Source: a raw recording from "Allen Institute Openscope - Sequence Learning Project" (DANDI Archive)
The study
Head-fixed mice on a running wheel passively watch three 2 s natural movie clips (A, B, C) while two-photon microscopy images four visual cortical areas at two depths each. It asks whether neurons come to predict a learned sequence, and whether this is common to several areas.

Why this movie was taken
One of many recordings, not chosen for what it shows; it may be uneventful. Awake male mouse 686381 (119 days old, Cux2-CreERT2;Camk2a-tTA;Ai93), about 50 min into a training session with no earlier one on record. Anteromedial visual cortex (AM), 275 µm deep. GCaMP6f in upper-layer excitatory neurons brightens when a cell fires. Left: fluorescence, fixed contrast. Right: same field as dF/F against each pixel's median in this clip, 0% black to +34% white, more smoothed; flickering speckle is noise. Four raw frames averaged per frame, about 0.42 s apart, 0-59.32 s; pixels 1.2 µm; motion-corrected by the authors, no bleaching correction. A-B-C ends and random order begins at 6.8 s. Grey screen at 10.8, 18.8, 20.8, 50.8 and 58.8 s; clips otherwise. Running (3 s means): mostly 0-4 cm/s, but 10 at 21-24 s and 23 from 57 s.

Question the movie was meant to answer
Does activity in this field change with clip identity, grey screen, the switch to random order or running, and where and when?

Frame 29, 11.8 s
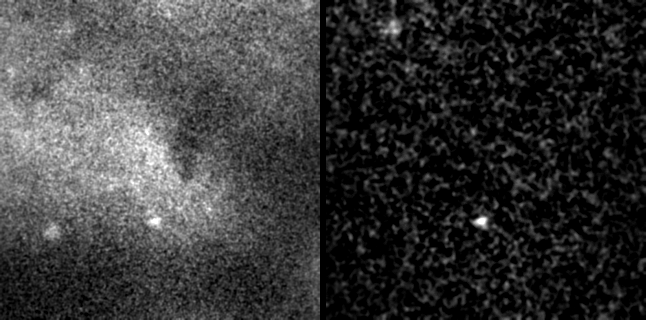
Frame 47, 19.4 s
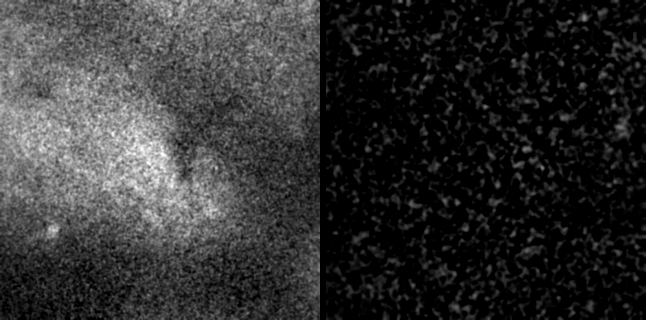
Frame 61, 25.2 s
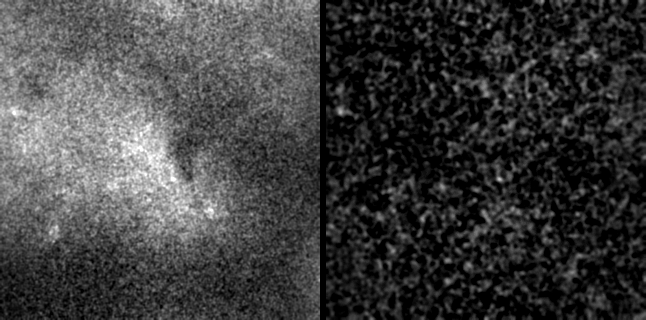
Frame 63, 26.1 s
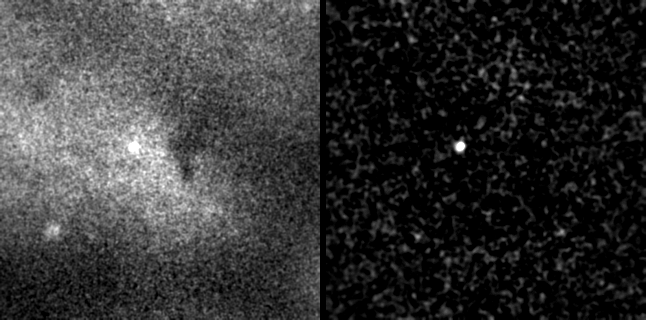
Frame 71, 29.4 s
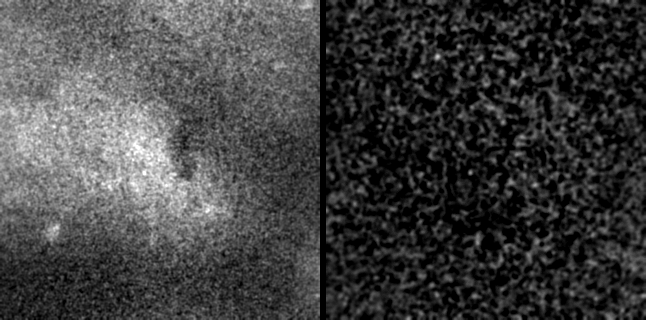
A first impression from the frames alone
One AM neuron fires unreliably, always 0.7-0.8 s into clip C. Seen: a soma-sized source at the same place brightens at 5.5, 13.5, 47.5 and 49.6 s, each time 0.7-0.8 s into clip C, and in no A, B or grey slot. It fires in four of nine C presentations. Hits follow B, grey, A and C, so the preceding clip does not decide the outcome. Misses (C at 6.8, 22.8, 26.8, 30.8 and 54.8 s) cluster in the middle of the movie, and the last two hits are in consecutive Cs. Known: neurons in AM can prefer particular movie segments. Inference: the cell detects one feature of C, while a slower gate (arousal, gaze, adaptation) decides whether it responds. The tight timing despite many misses is the notable part.

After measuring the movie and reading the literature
One neuron answers one movie moment, sometimes
In one minute of recording from a mouse watching three short movie clips, one cell of the visual area AM lit up only about 0.7 s into clip C, in four of the nine fully seen showings, which fits the precise but unreliable movie responses already described in visual cortex.

What cannot be tested here comes first. This is one minute of one session, with no pupil or gaze, and without the full raster that would prove tuning. The one check at another time did not clearly support it: at the cell's expected place 13 days later, at the image edge, one event falls 0.86 s into C and a similar one 0.75 s into B.

Within the minute, the observation holds. One small source in AM brightens in four of nine fully seen C showings, 0.66 to 0.84 s after onset, by 16.5 to 20.0% dF/F (7.3 to 8.9 robust SD), and in none of 20 other slots. The five misses are flat, below a 6.8% limit. Image shift, focus and a static cell do not explain them. It is the only one of 23 sources with more than two events. Clip-label tests give p = 0.003 and 0.02; a circular shift of the times preserves the pattern in 6% of shifts, a weak test that does not help. Frames average four raw frames over 0.42 s, which limits timing and hides tiny transients but cannot create clip selectivity.

The interpretation is half supported. A response to a particular moment of C is well supported for this minute; the feature is inference. The slow gate is not supported: hits and misses alternate as in a random order, six runs against 5.4 expected, and running differs in only one miss. Nine trials cannot exclude a gate.

How common is it? Over six movies, 12 of 40 sources with at least four events are locked to one clip and phase, where shuffles expect about 0.2. Eight are in LM of the same mouse, two in V1, one in PM, and this one; another PM movie and a later AM movie have none. My first version overstated the likeness: the LM sources I cited as 6 of 10 respond above 4 SD in 8 of 10 when measured like this cell. Seven of the 12 show any flat miss, and three of 12, this cell included, are flat in half or more. So frequent failure recurs, but in a minority.

The nearest paper I opened, PMC8397750, describes temporally precise but stochastic movie episodes in V1; PMC10619982 finds movie-fields in nearly all AM-PM units. What remains new is one more example in AM. The dataset record has no such result, and no source paper was found. A movement of the event centroid leaves a small chance of two overlapping sources. I commit to a clip-specific, low-reliability visual response, about 80% likely, with the cause of the failures unknown.

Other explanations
1) A slow gate (arousal, gaze, adaptation) decides hit or miss: about 25% as a contributor (compatible with the main reading). Against: no clustering of misses; running differs in only 1 of 5 misses (10 cm/s at 22.8 s); consecutive hits at 46.8 and 48.8 s oppose simple adaptation. For: the 6.8 s miss directly follows a hit, as adaptation would give, and three misses are in a row. Neuropil is 1509-1532 in hits and 1474-1530 in misses, overlapping, though two misses are lower (1474, 1506) than every hit. Pupil and gaze untestable. 2) Focus or motion causes the misses: about 3%; static-cell brightness and image correlation overlap, although the static cell is on average slightly brighter in hits (1755-1781 against 1722-1769). 3) Chance coincidence of spontaneous events: about 5%, given p = 0.003 to 0.02 for the clip labels, a 6% circular-shift rate and no clear lock later. 4) Two overlapping sources: about 8%, from the centroid movement. 5) Order or surprise response: about 3%; one hit is inside A-B-C (4.8 s), three in random order, and the first out-of-order C (6.8 s) is a miss.

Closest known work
Nearest, opened: PMC8397750 (Xia et al. 2021; passages read). Mouse V1 layer 2/3 cells respond to repeated natural movies sparsely, with temporally precise but stochastic spiking in well-timed episodes (median 0.66 s), varying largely stochastically across trials. Same phenomenon; differs in area (V1, not AM) and indicator (GCaMP6s). PMC10619982 (Purandare and Mehta 2023; passages read): 97.1% of AM-PM broad-spiking units are movie-tuned with discrete movie-fields, and tuning persists in stationary data and in both pupil halves. Differs: electrophysiology, another movie, average tuning. PMC8967903 (Christensen and Pillow 2022; passages read): reliability (gratings) rises with running across visual areas; this mouse was mostly still. PMC10849505 (passages read): V1 sequence learning; no direct match. PMC6948932 was tried but is not in the open collection. Left as new: only one further example, in AM with GCaMP6f; nothing in kind.

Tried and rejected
Sub-threshold responses in the missed C slots: none. Running, neuropil, focus, image shift or static-cell brightness as the cause of misses: overlapping between hits and misses. Clustering of misses: none. Other field activity per C slot: 5,1,2,2 in hits and 0,5,2,0,0 in misses, not decisive. Circular shift of event times: 6%, weak and not in favour. Later AM movie of the same mouse, registered (shift +31, -11 px, match 0.94 low-pass, 0.75 high-pass): at row 222, column 4 the largest value is at C+0.86 s (9.8%, 5.4 SD), the next at B+0.75 s (7.4%, 4.1 SD); mean C 0.86, B 0.51 SD. Locked-source counts against uniform times and label shuffles: run. Unlocked repeat sources are the majority outside LM (28 of 40 overall), some of which keep one clip but not one phase. Local registration first failed on a library argument and was redone. Processing: each frame averages 4 raw frames and is smoothed and shrunk. Averaging sets the 0.42 s timing grain and could hide very small or brief transients, so a 'miss' means below about 6.8%; it cannot make clip-selective events. The median baseline makes no events either, and I used the left panel, not the dF/F display. The authors' projection of this plane could mix out-of-focus light; annulus subtraction does not exclude a stacked neighbour. The one-minute excerpt is the main limit: the 4 of 9 rate and the order of misses may not hold over the session.

